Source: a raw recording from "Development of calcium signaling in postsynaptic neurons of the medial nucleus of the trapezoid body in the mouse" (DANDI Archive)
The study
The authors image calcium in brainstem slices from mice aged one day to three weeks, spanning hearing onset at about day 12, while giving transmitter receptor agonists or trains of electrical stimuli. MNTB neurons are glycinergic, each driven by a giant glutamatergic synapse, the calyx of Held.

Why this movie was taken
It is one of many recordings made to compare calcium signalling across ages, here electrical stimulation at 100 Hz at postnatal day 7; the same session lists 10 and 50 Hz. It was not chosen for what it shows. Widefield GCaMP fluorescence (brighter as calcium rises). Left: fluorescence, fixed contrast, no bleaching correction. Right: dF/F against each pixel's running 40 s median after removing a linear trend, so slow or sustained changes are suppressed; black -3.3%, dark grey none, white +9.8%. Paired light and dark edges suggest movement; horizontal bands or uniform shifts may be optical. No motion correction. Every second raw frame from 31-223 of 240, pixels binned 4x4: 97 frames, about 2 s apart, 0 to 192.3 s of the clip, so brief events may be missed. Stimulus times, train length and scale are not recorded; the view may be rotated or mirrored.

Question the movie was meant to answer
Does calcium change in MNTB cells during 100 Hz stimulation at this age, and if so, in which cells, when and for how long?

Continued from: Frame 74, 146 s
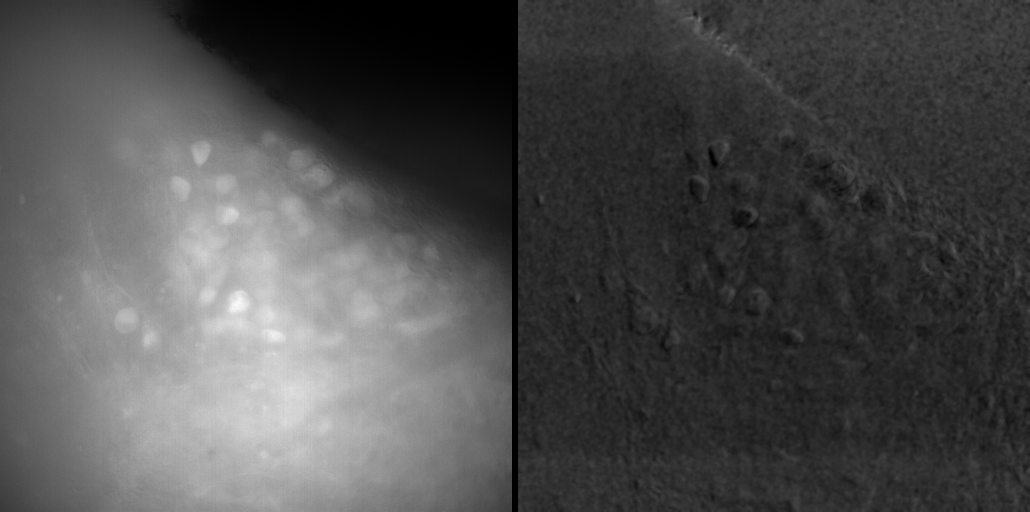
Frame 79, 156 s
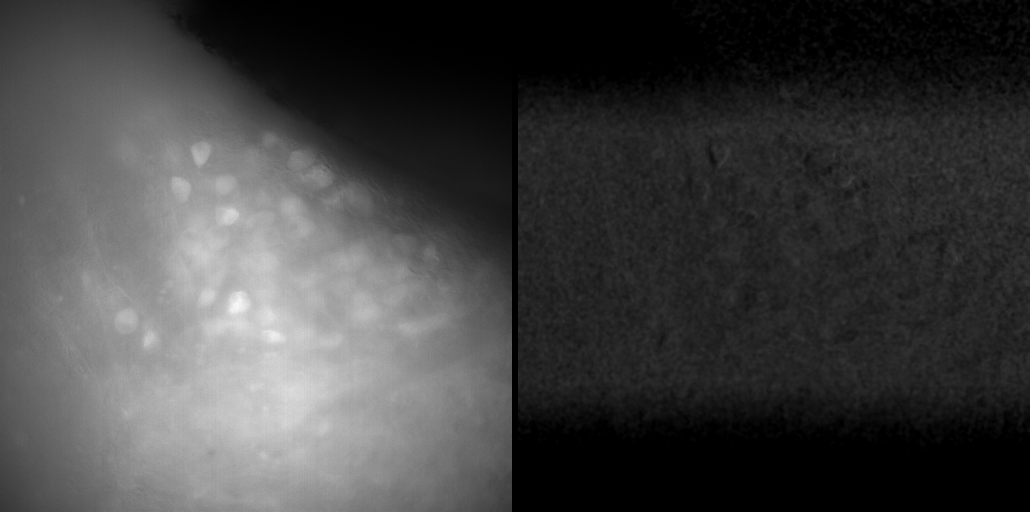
The MNTB neurons stay at rest while the slice shifts once more and settles: no soma fills between 146 and 156 s, including the two that responded most clearly at 92 to 98 s. Paired rims sharpen at 148 to 150 s on the isolated pair, the central neurons and cells beside the slice edge, as the edge itself brightens, then fade together by 152 s. A calyx-driven calcium load should instead fill individual cells and decay at each cell's own pace. The somata that looked dark at 146 s also return toward grey, supporting movement rather than a calcium fall.

The abrupt darkening of both flanks at 156 s crosses bath as well as tissue, so it is optical, not silenced neurons or inhibition. Most of the nucleus lies in the unaffected band between them and remains readable, with no sign of a second effective train, though a weak or very brief response could be missed.

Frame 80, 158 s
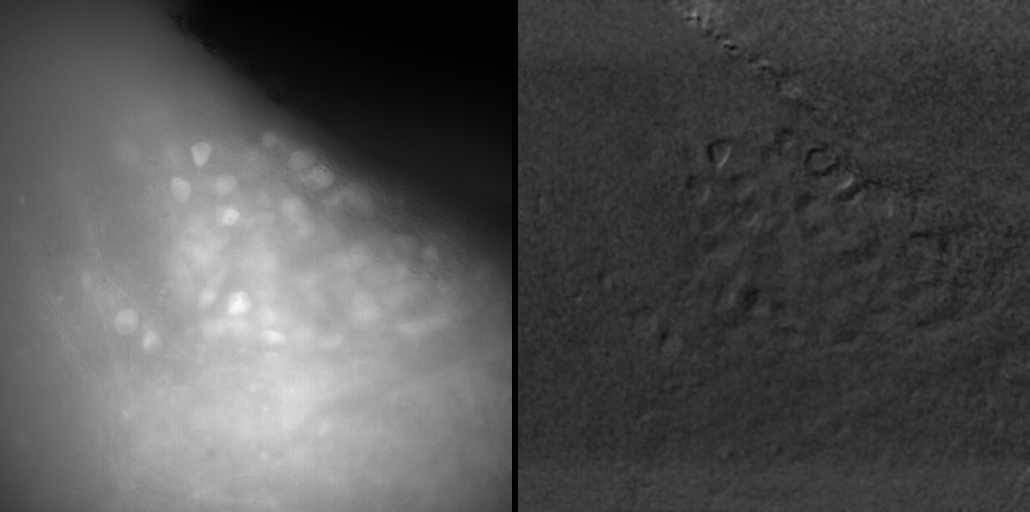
The MNTB neurons stay at rest as the slice moves again: between 156 and 158 s no soma fills, and the same cells remain brightest in raw fluorescence. Rims return together on somata across the nucleus and along the slice edge, so the tissue had not settled for long. One neuron near the edge is outlined by an almost complete dark ring around a grey centre, while others have one-sided light and dark crescents. This mix suggests a change in depth as well as a sideways shift. Calcium entry driven by a calyx should instead raise the cell's interior, and the dark patch beside the brightest central neuron is no better evidence of calcium falling.

Both flanks recover within one sample, over bath and tissue alike, confirming that their darkening was optical rather than inhibition. With them readable again, no cells there stand out as filled, though a brief or weak response could have been missed.

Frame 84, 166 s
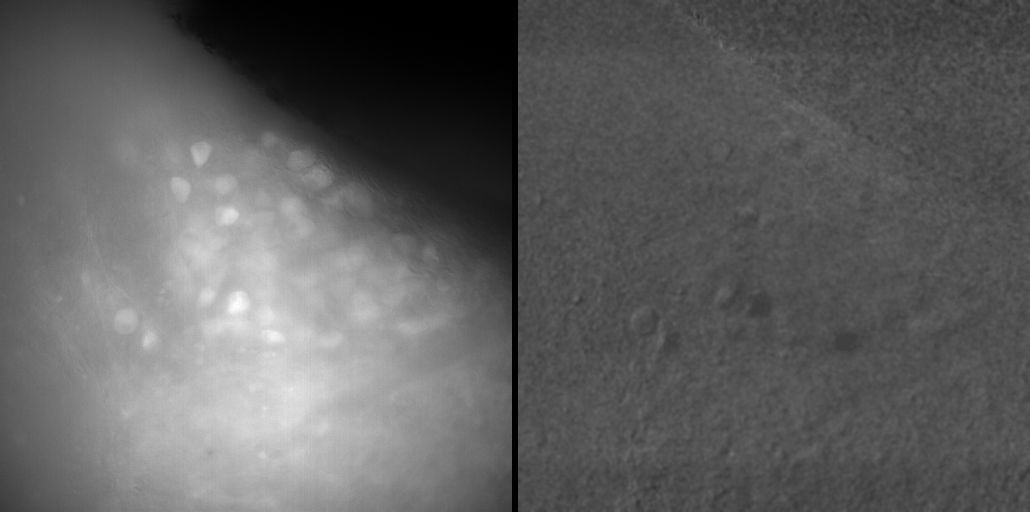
The MNTB neurons show no new calyx-driven response, but a few begin to brighten slowly. Rims fade through 162 s and nearly vanish by 164 s as the tissue resettles, and no soma fills strongly, as the middle one did at 92 to 94 s.

Two somata, the brightest central neuron and one farther along the cluster's deeper border, stand out as darker patches by 162 to 164 s, and a smaller patch marks a bright neuron on the side away from the bath. This deeper-border cell is not the one that filled at 92 s. The patches are not inhibition or calcium falling below rest: they sit at the no-change level while the surroundings brighten, and a flat patch is what the running median leaves where a cell rises steadily. Raw fluorescence agrees, because these cells are already creeping up against their surroundings, by about 1 to 2% since 150 s in the clearest case, the neuron away from the bath. Slow calcium entry or store release could do this; a small focus change could too.

By 166 s the larger neuron of the isolated pair and the cell beside the brightest neuron have faintly pale bodies. Both have dark borders or dark neighbours, so renewed movement explains them at least as well as calcium entry.

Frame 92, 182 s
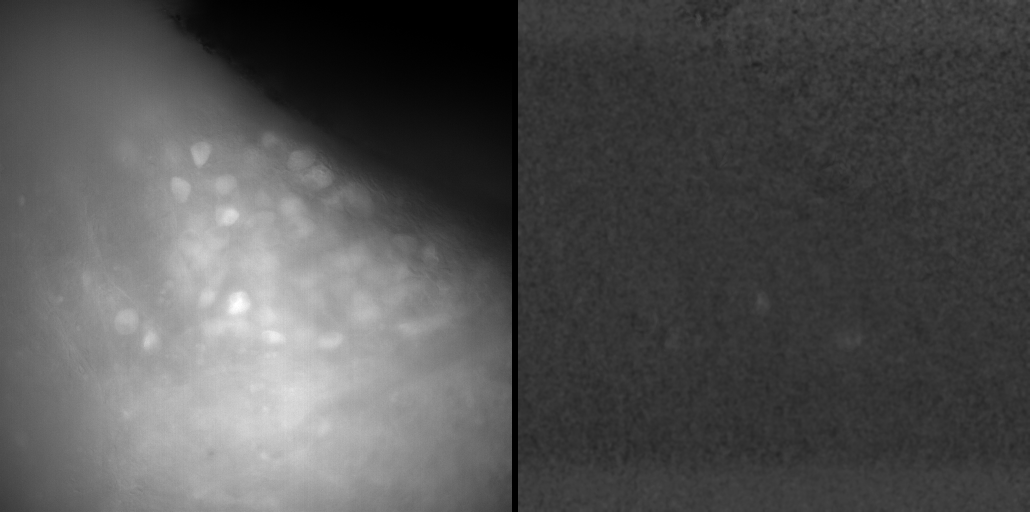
The MNTB neurons show no second strong calyx-driven response, but a few cells slowly brighten by themselves. The brightest central neuron and the one farther along the deeper border lose their dark dF/F contrast by about 176 s and look faintly pale by 182 s, after most rims have gone. In raw fluorescence both gain about 3% on their immediate surroundings between 166 and 182 s, most clearly the deeper-border neuron, and a bright neuron on the side away from the bath gains about 1%.

Several neighbouring somata stay level over the same period, so changing background light or bleaching does not explain the gain. Calcium may be building up slowly in these cells, through spontaneous firing, leak or store release, over tens of seconds rather than the few seconds of the earlier response. A small change in their depth of focus could also brighten them, and the tissue does move: rims sharpen across many somata at 168 to 172 s and the slice edge turns dark by 174 s.

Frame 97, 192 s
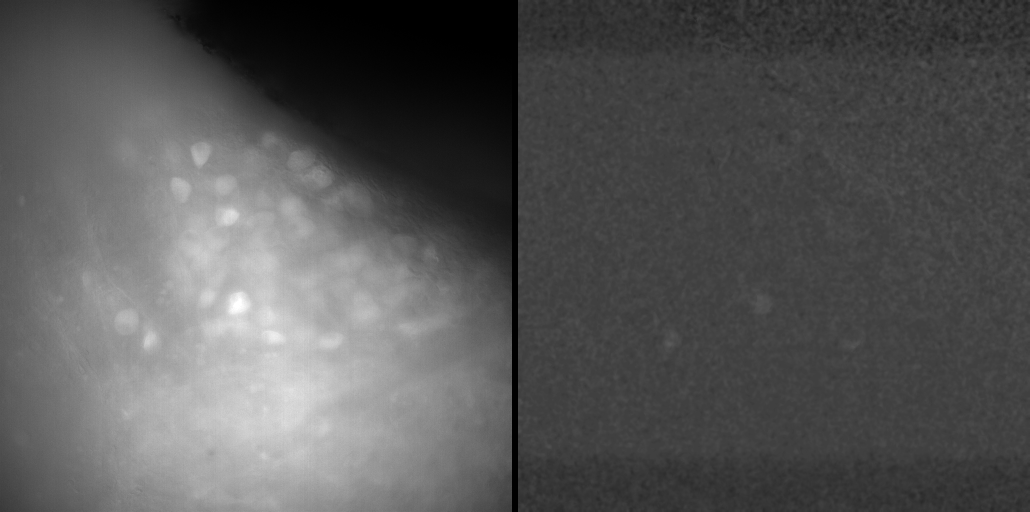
The MNTB neurons end the clip without a second strong calyx-driven response, although a few cells remain slowly raised. The brightest central neuron stays faintly pale from 182 to 192 s, including at 186 and 192 s, when most rims are gone, and its raw fluorescence is now among its highest of the clip relative to its surroundings. The neuron farther along the deeper border holds its gain in raw fluorescence, even though its dF/F patch shrinks to a thin crescent as the running baseline catches up. The smaller neuron of the isolated pair is also faintly pale at 192 s.

Modest spontaneous firing, store release or slower calcium clearance could hold these cells up, but so could a small focus change. Uneven bleaching is unlikely, because the deeper-border neuron gains brightness outright.

The slice edge turns dark at 184 s, then bright with rims on many somata at 188 to 190 s, so the tissue moved rather than the calyces firing. The clearest calcium response thus remains the brief one from 92 to about 98 s, uneven between cells and spread through the surrounding tissue; its link to the train is inferred.

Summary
MNTB principal neurons are each driven mainly by a calyx of Held. Its glutamate triggers spikes and can let calcium enter through NMDA receptors and voltage-gated channels; buffers, pumps and exchangers then restore rest. In this week-old slice, no group of neurons responded from 0 to 90 s. One neuron, the larger of the isolated pair, brightened slowly by about 5% between 36 and 58 s and then declined over more than a minute. Rims on many somata showed repeated tissue movement, and bands crossing tissue and bath were optical.

Between 90 and 92 s fluorescence jumped by about 14% across the nucleus and surrounding tissue. A soma in the middle of the nucleus filled above this rise, peaking at about 21% at 94 s, when a neuron near the slice edge and some blurred somata also stood out. The slice shifted sideways by about a tenth of a soma's width at 94 s and slid back by 132 s. About half of the rise had gone by 96 s, about nine tenths by 98 s in the middle soma and surrounding haze, and nearly all by 110 s.

No second strong response followed. Three bright neurons rose slowly later, by about 4 to 8% over their surroundings by the end.

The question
Yes, with the link to the train inferred. Calcium rose abruptly between 90 and 92 s, peaked in the nucleus at 94 s and was mostly cleared by 98 to 100 s. The clearest cells were the middle soma (92-98 s) and the edge neuron (from 94 s, still visible at 98-100 s); a deeper-border soma and blurred cells away from the bath were weaker. A widespread rise in out-of-focus cells, processes and surrounding tissue accompanied them, and bath light rose by only a few percent. The brightest central cell and isolated pair rose no more than their surroundings, though out-of-focus light could mask weak responses. Two other P7 recordings at 100 Hz rise at the same clip time, so a stimulus-locked response is likely, although stimulus times are not stored and a small optical share cannot be excluded.

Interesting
1. The two clearest responders were hardly brighter than their surroundings at rest, while several bright somata rose less than the tissue around them. Bright cells might have high resting calcium, partly saturated GCaMP or poor health, or simply undriven axons. Low to moderate confidence, from few cells. Test with ratiometric calcium imaging and patch recordings of calyceal input.

2. Clearance differed by place. The middle soma and surrounding haze fell in step, while the edge neuron kept its excess longer, at about two thirds of its maximum at 98 s. Tissue outside the nucleus peaked at 92 s, before the nucleus at 94 s, perhaps because fibres respond and clear first. Low confidence, because sampling was every 2 s and the slice moved. Test with faster two-photon imaging of somata and axons.

3. Single neurons rose slowly without their neighbours: the larger isolated cell before the response, and later the brightest central neuron, a bright neuron away from the bath and another deeper-border neuron, not the one that filled at 92 s. Slow calcium accumulation from spontaneous firing or store release is possible; small local focus changes remain plausible. Low to moderate confidence. Test with a calcium-insensitive reference fluorophore and longer recordings, with and without TTX or store depletion.

